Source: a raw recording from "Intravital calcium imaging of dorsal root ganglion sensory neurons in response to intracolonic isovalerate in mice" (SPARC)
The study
The authors image sensory neurons in the intact, surgically exposed L6 dorsal root ganglion of isoflurane-anaesthetised NaV1.8-GCaMP6s mice, males and females, with the spine held in a stereotactic frame. Isovalerate (200 µM) is delivered into the colon through a rectal catheter. A separate group receives alosetron, a 5-HT3 receptor antagonist, 10 minutes beforehand, to test for serotonergic signalling.

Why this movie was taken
It is one of many recordings made to compare neuronal activity at baseline and after isovalerate, with and without alosetron. This animal is in the isovalerate enema group, without alosetron. Grey is GCaMP6s in NaV1.8 neurons, brighter when calcium rises. Single-panel confocal view, 1.66 µm per pixel (field about 850 µm), 428 frames about 1 s apart, 0 to about 434 s. The enema time, and which protocol step this file covers, are not recorded, so it may be baseline, treatment or both. Images are lightly smoothed, gamma 0.7, with one contrast for the whole movie; movement is not corrected. The recording was not chosen for its content and may be uneventful.

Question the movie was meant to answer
Does the calcium signal of individual sensory neurons change during the recording, and if so, in which cells and when?

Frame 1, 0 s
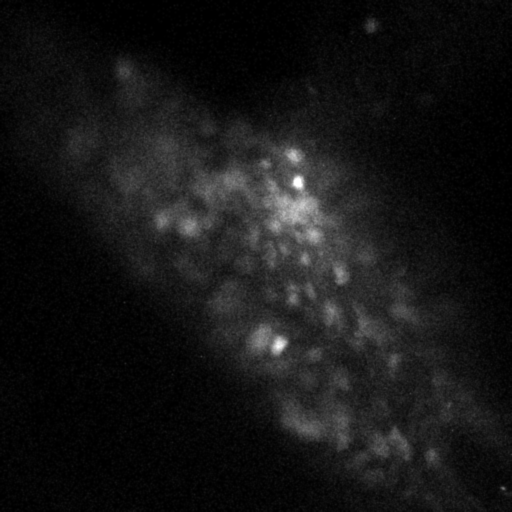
The L6 dorsal root ganglion holds the cell bodies of pseudounipolar sensory neurons, each with one axon branch to the periphery and another into the spinal cord. GCaMP6s is restricted to the NaV1.8 lineage, mostly nociceptors and other small-diameter afferents. When spikes invade a soma, voltage-gated channels admit calcium and the reporter brightens, then fades over seconds as calcium is pumped out. Only a minority of L6 neurons supply the colon, under a tenth in mouse (PMC6513768); the rest serve skin, muscle and other pelvic organs. In other work, isovalerate, a bacterial metabolite, stimulates enterochromaffin cells to release serotonin, which excites nearby afferent endings through 5-HT3 receptors. The experiment asks whether that gut signal reaches these cell bodies, though this file may hold only baseline.

At the start, dozens of somata, many roughly 20 µm across, carry dim to moderate signal, while large hazy patches are probably neurons below the focal plane. Three small neurons stand out: a pair just above the dense central cluster and one at the ganglion's lower edge, beside a larger, dimmer soma. They may be firing, have high resting calcium, or simply express more reporter. One frame cannot tell a quiet ganglion from an active one, so brightness changes over time must decide.

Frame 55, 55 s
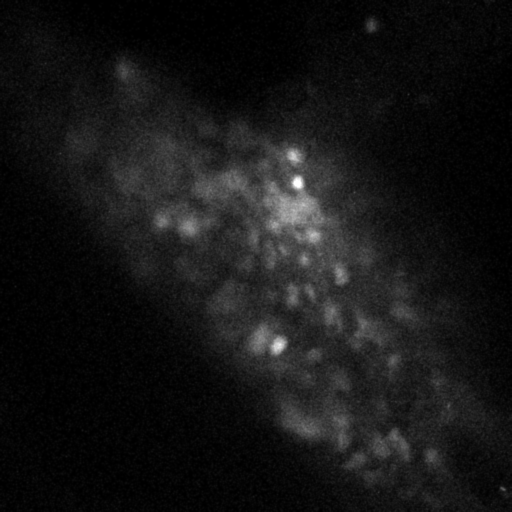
Individual neurons in the ganglion are already firing on their own schedules, though most somata stay flat. A soma on the right flank of the dense cluster brightens by about a quarter near 15 and again near 22 s. A small one below the cluster jumps by about half at 20 s, and two at the lower end flash near 30 and 48 s. Each rises within a second or two and loses half its extra signal in roughly 2–5 s, as expected when a short spike burst loads a soma with calcium that pumps then clear. Steady neighbours rule out movement as the cause.

One small soma at the lower end swells and fades repeatedly, peaking near 6, 22, 39 and 54 s, so its drive is rhythmic rather than sporadic. The small soma beside the upper bright pair loses about a third of its signal by 35 s, with small rebounds near 21 and 42 s. Its neighbours do not follow, so it is probably clearing calcium after earlier firing.

The upper bright pair holds its signal, which favours high reporter expression or raised resting calcium over a burst. The bright neuron at the lower edge slips by nearly a tenth, and the dense cluster by slightly more. No wave of recruitment is seen.

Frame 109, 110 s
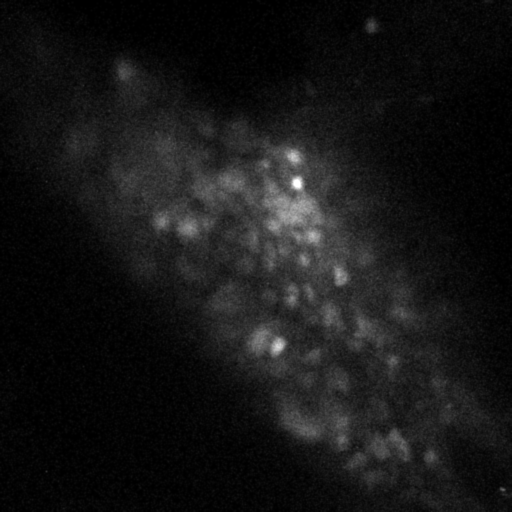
Scattered neurons fire discrete bursts through this interval, each at its own time. The right-flank soma gives its strongest ones, brightening by about half near 60 s and again from 99 to 109 s, which explains why it looks fuller at 64 and 101 s than at 55 and 91 s. A soma left of the dense cluster fires from 62 to 70 s, and two at the lower end near 90 and 94 s. Close by, a neuron barely visible at rest appears at 102 s, more than doubles its signal and halves again in about 3 s. So dim neurons here can respond, and a soma need not be bright at rest to be active.

The small soma at the lower end keeps cycling, with peaks near 66, 81 and 106 s. The soma beside the upper bright pair stays low until about 98 s, then climbs steeply and is distinct again by 110 s. The steady pair next to it makes renewed firing much more likely than a focus change.

The lower bright neuron has now lost about a fifth of its starting signal while the upper pair has barely changed, so the loss is not uniform bleaching. The staggered timing looks like independent ongoing afferent activity rather than one shared stimulus, but without the enema time its source is unknown.

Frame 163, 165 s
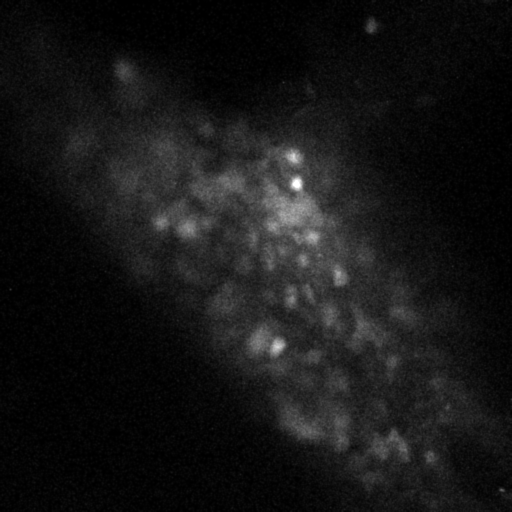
Some neurons now sustain their firing while others keep bursting briefly. The small soma beside the upper bright pair holds a raised, rippling plateau from about 105 to 157 s, then falls to half by about 164 s, the pattern of prolonged drive that stops and lets calcium clear. The bright pair beside it does not change, so this is not blur. At the ganglion's right margin another neuron rises by about three quarters between 126 and 140 s, and a small soma at the lower end by about half near 133 s.

The right-flank soma fires again near 150 and 160 s, within about two seconds of a neuron at the lower end on both occasions. A shared input is possible, though two coincidences prove little. The rhythmic soma peaks near 123, 135 and 152 s and is in a trough by 165 s, which is why it looks blurred then.

Most somata remain flat. In other work, about 4% of mouse sensory neurons showed spontaneous transients under ketamine–xylazine, against about 14% awake (PMC6625980), so scattered firing is plausible without any gut stimulus. Isoflurane may differ.

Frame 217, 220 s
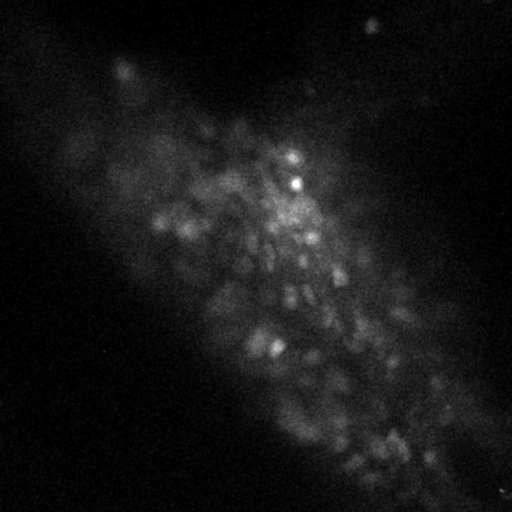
Several neurons fire close together between about 186 and 194 s: a soma left of the cluster, a small one below it, the right-flank soma and at least one other, each rising by roughly a fifth to a half. This is the tightest grouping so far, and a common input such as a body movement or handling is possible, but nothing in the recording identifies one.

Immediately afterwards the tissue moves. From about 191 to 218 s the bright somata left of the cluster lose about a fifth of their signal, and the top cell of the upper pair dips, while other cells sharpen. Recovery has begun by 220 s. Opposite changes in many cells at once fit a shift through the focal plane, so small changes in this window should not be read as calcium. A right-side soma that rises by about 65% near 213 s and decays within seconds stands out from this and is probably firing.

The small soma at the lower end, dim at 165 s and distinct at 220 s, is the rhythmic neuron, which peaks near 172, 198 and 218 s while its neighbours do not cycle. The soma beside the upper pair has stayed low since about 170 s.

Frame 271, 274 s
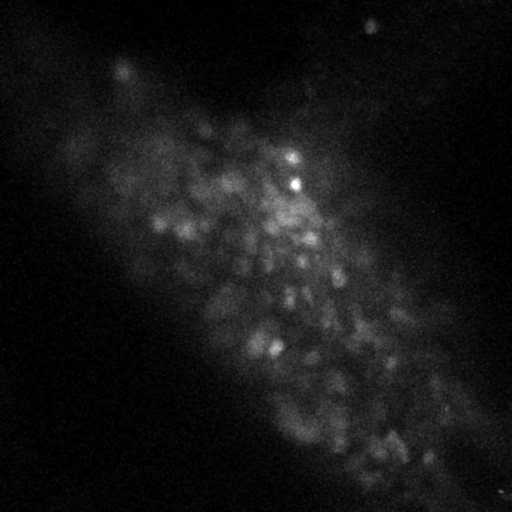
The ganglion returns to focus by about 240 s and firing continues in a few neurons. A dim soma on the right side of the lower half doubles its signal near 226 s, with a smaller step just before, and decays to half in about 3 s. A lower-end neuron fires near 231 s and the soma left of the cluster near 257 s, each by about a third. The right-flank soma, which fired repeatedly up to 190 s, is now silent. Its resting signal is unchanged and it is still in view, so the silence probably reflects less spiking rather than loss of focus.

The rhythmic soma at the lower end peaks near 232 and 262 s and is in a trough at 274 s, which explains its blurred look. A second small soma, just left of the cluster, gives weaker pulses roughly every 20–30 s, near 231, 251 and 273 s. The two do not keep step, so neither movement nor one shared pacemaker explains both.

The lower bright neuron keeps dimming smoothly, without bursts. Nothing here marks the arrival of a colonic stimulus, and the change in which cells are active could come from the enema, anaesthetic depth or chance.

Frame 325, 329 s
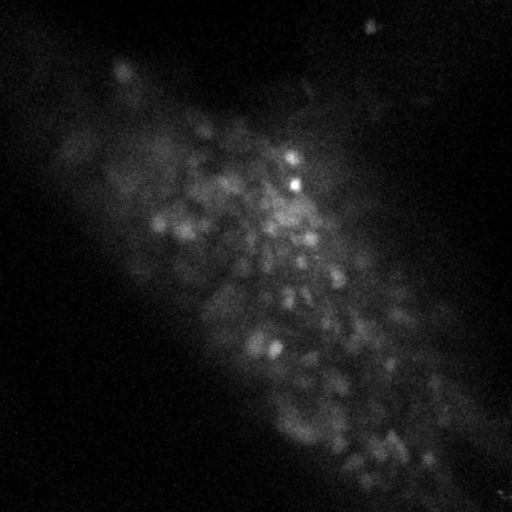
Slower calcium signals appear on the left side of the ganglion as brief bursts become fewer. A soma left of the dense cluster rises by about two thirds from about 275 s, peaks near 289 s and returns by about 302 s, a longer event than the earlier flashes and probably a train of spikes rather than one short burst. Near it, a small soma starts to brighten gradually. The soma below the cluster that fired at 20 and 189 s fires again near 321 s, by nearly a half, with the same quick rise and decay in seconds.

The rhythmic soma at the lower end peaks near 282, 292, 311 and 326 s. That is why it is blurred at 274 s yet clear at 311 and 329 s: it is cycling through calcium rises, not drifting in and out of focus. The whole field moves only about a micrometre sideways in this interval, smoothly.

These recurring transients show that the reporter works and that some of these neurons can still fire under anaesthesia. They do not show that colonic afferents are among them, and silence in the other somata could still mean no drive or spikes too sparse to detect.

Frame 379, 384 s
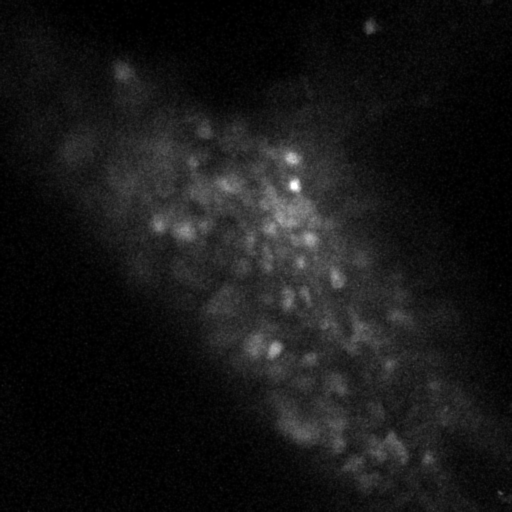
Calcium stays raised in a small group of neurons left of the dense cluster, while few brief bursts occur elsewhere. The small soma that is more distinct at 384 s has roughly doubled its signal since about 270 s, reaching a rippling plateau from about 350 s. The ripples, a few seconds long, suggest repeated firing on top of the slow rise. A second soma nearby, which fired around 289 s, begins to climb again after about 360 s. Another neuron above them also brightens, but it has done so smoothly for minutes, as has much of that side of the ganglion, so slow tissue drift probably contributes to the trend.

The weakly pulsing soma gives a stronger pulse near 355 s. The rhythmic soma at the lower end stays raised with shallower troughs from about 345 to 375 s, as if its bursts came closer together, then dips and rises again by 382 s.

Sustained activity in one region could reflect a shared peripheral target, since the tissue is not simply moving as one, but this is a guess. The somata do not reveal which organ they serve.

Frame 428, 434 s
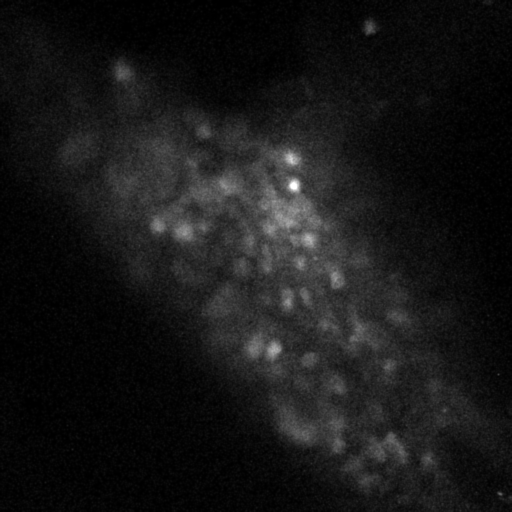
The ganglion ends the recording with a few neurons still active left of the dense cluster. One soma there brightens to a peak near 393 s, falls within about 10 s and rises again towards 427 s. A second steps up near 390 s and stays high to the end, the longest elevation it has shown. The small soma that was distinct at 384 s fades but still flickers. Their different time courses argue for separate calcium changes, although slow drift has also brightened this side of the ganglion.

The weakly pulsing soma gives its largest pulse near 418 s, and the rhythmic soma at the lower end keeps cycling, with troughs near 391 and 424 s and peaks near 413 and 428 s. The upper bright pair is nearly as bright as at the start. The lower bright neuron has lost about 40% over the recording without a single burst, from slow drift in depth or a slowly falling resting calcium.

So the calcium signal does change in individual neurons, at different times in different cells. That shows ongoing afferent activity, but without the enema time it cannot be assigned to isovalerate, serotonergic signalling or spontaneous firing.

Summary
The L6 ganglion houses somata whose peripheral axons sample colon, skin, muscle and other pelvic organs. When spikes invade a NaV1.8 soma, calcium enters and GCaMP6s brightens, then fades over seconds as calcium is cleared. From 0 to 434 s most somata stayed flat, but roughly 20 gave discrete calcium transients, rising in a second or two and usually halving in 2–5 s. A right-flank soma fired repeatedly up to 190 s and then fell silent. A small soma beside the upper bright pair held a plateau from about 105 to 157 s. One small soma at the lower end cycled throughout, typically every 15–20 s. After about 275 s brief bursts became fewer, while slower rises appeared left of the dense cluster. Movement has a smaller role: the ganglion drifted sideways smoothly by about 10 µm, and a shift through the focal plane at 191–218 s, afterwards largely reversed, changed many cells together. The upper bright pair stayed nearly constant, but the lower bright neuron lost about 40% and the cluster about a third, smoothly.

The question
Answered for the cells in focus: yes, individual neurons change, each mainly on its own schedule. Clear examples are the right-flank soma (15, 22, 60, 99–109, 150, 160 and 190 s), a soma below the cluster (20, 189 and 321 s), a lower-end neuron that more than doubled at 102–108 s, one at the right margin (126–140 s), one in the lower half (226 s) and several left of the cluster (62–70, 275–302 and from about 350 s). Four or more somata fired between 186 and 194 s, the nearest thing to joint recruitment. Whether isovalerate caused any of this is not answered: the enema time is unknown, colonic neurons are not identified, scattered transients also occur spontaneously under other anaesthesia (PMC6625980), and serotonin cannot be tested without an alosetron comparison. Weak events, and small changes during the focal shift, may be missed or misread.

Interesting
1. A single small soma at the lower end cycles through calcium rises all recording while its neighbours stay out of step, so focus cannot explain it (high confidence). It may follow rhythmic contractions of a pelvic organ or oscillate intrinsically; that is a guess. Recording bladder and colonic pressure together with imaging, then blocking the peripheral nerve with lidocaine, would separate these.

2. Which cells are active changes: the right-flank soma stops after 190 s, and sustained signals appear left of the cluster after about 270 s. The grouped firing at 186–194 s comes just before the tissue shift, so body movement or handling is possible, as is the enema. A logged enema time, vehicle control and retrograde tracer in the colon would decide.

3. The lower bright neuron, the dense cluster and a soma below it dim smoothly, while a compact soma-sized body lying apart from the ganglion and several left-side cells brighten. Uniform bleaching cannot do both; tilt in depth is likely (moderate confidence), slow calcium change possible. Volumetric imaging with a calcium-independent reference fluorophore would test this.

